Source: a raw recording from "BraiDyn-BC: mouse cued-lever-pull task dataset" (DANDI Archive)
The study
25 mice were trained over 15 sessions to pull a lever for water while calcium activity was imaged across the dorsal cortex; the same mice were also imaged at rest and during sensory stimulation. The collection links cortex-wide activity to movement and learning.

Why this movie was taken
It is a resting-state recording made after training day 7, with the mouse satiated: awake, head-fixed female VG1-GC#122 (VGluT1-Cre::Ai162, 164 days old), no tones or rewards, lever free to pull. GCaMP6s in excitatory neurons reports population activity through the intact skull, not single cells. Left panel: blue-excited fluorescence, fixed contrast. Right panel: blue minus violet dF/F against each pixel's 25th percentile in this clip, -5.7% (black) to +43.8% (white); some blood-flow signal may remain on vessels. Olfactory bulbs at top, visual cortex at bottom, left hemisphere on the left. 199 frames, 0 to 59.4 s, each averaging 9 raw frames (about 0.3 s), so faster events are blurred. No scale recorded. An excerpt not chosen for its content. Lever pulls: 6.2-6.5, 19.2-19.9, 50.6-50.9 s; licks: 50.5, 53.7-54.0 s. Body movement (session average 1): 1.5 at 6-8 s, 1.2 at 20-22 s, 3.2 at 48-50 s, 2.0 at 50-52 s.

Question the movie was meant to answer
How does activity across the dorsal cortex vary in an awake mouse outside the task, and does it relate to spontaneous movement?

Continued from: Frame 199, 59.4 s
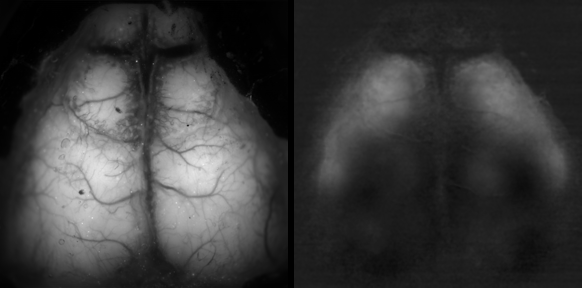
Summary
The dorsal cortex behaved as coupled areas switching between brief volleys, silence and longer regional states. Fifteen brief volleys occurred in 59 s. In six, frontal motor and somatosensory populations fired together while most of visual cortex stayed low (1.5, 12.6, 24.0, 41.4, 43.8 and 55.5 s). Nine recruited most of the cortex (9.9, 13.8, 15.9, 27.0, 30.3, 32.1, 33.9, 38.1 and 58.5 s). GCaMP6s usually rose within about 0.3-0.6 s, stayed above half-height for about 0.6 s and was gone within about 1 s, so firing was probably brief and synchronous. Reciprocal corticocortical, callosal and thalamic connections probably spread it, and inhibition or local gating ended or confined it.

Visual cortex was often active while sensorimotor cortex was silent (3.3-4.2, 15.6, 36.9, 42.6, 45.6 and 56.7 s). The hemispheres were mostly symmetric, but visual cortex often was not (right at 9.0 and 43.5 s, left at 26.4 and 57.6 s). Around pulls and strong movement, activity lasted longer: somatosensory bands persisted at 7.8, 20.4-22.5 and 48.9-52.2 s. The movie ended at 59.4 s with anterolateral and lateral cortex active and medial and posterior cortex quiet.

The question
This movie answers the question partly. It clearly shows that activity outside the task varies by area and from second to second: compare visual cortex alone at 15.6 s, the sensorimotor state at 41.1 s and anterolateral activity at 59.4 s.

Its relation to movement depends on the area. In two-second bins, medial somatosensory activity followed the load sensor (rank correlation 0.64; 0.56 without the big movement at 48-52 s) and averaged 20% when movement was at or above its session average against 6% otherwise; frontal and retrosplenial activity did not follow it (0.12 and -0.03). A somatosensory band followed all three pulls, no stronger on the left, opposite the trained right paw. The patterns before the pulls differed. All fifteen volleys fell in bins with below-average movement (0.4-0.9), and the three longest gaps between volleys, 8-12 s, each contained a pull. Three pulls and one minute in one mouse cannot establish cause.

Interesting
1. The volleys belong mainly to rest. They came 1.2-4.2 s apart within runs, with no fixed rhythm, so unlogged body movement is an unlikely cause; the confinement to low movement is only suggestive here (p about 0.06 against shifted times). Similar volleys appear in resting minutes of two other mice, mostly at low movement, and in this mouse 11 days earlier, where some came during movement; none appeared in a task minute from a further mouse. They could be the synchronised state of quiet waking, or interictal-like events: their rate, about 0.25 per second, and bilateral form match those, but visual cortex, usually spared there, often joined. Such events were absent in seven Slc17a7-Cre;Ai95 mice and seen in one of five Slc17a7-Cre;Camk2a-tTA;Ai93 mice [PMC5604087]; the Ai162 line was not among those I found tested. I am confident of the volleys, not their cause. ECoG with face and pupil video, and littermates given doxycycline through development to suppress Ai162 expression, would separate these.

2. Visual cortex became active while sensorimotor cortex was silent about 1-2 s after 9 of the 14 volleys that could be followed, against about 27% expected at shifted times, including volleys it barely joined (41.4 to 42.6 s; 55.5 to 56.7 s), but not after 33.9 s. This could be release from inhibition or renewed thalamic drive. Moderate confidence; repeat over the full session in darkness with eye tracking, and silence visual thalamus.

3. The olfactory bulbs followed body movement (rank correlation 0.69), perhaps through sniffing. They brightened after some volleys (14.4, 33.0 and 41.7 s), but across all volleys no more than expected by chance. Low to moderate confidence, since blood-flow residue remains possible. Record respiration and bulb electrical activity, and block nasal airflow.

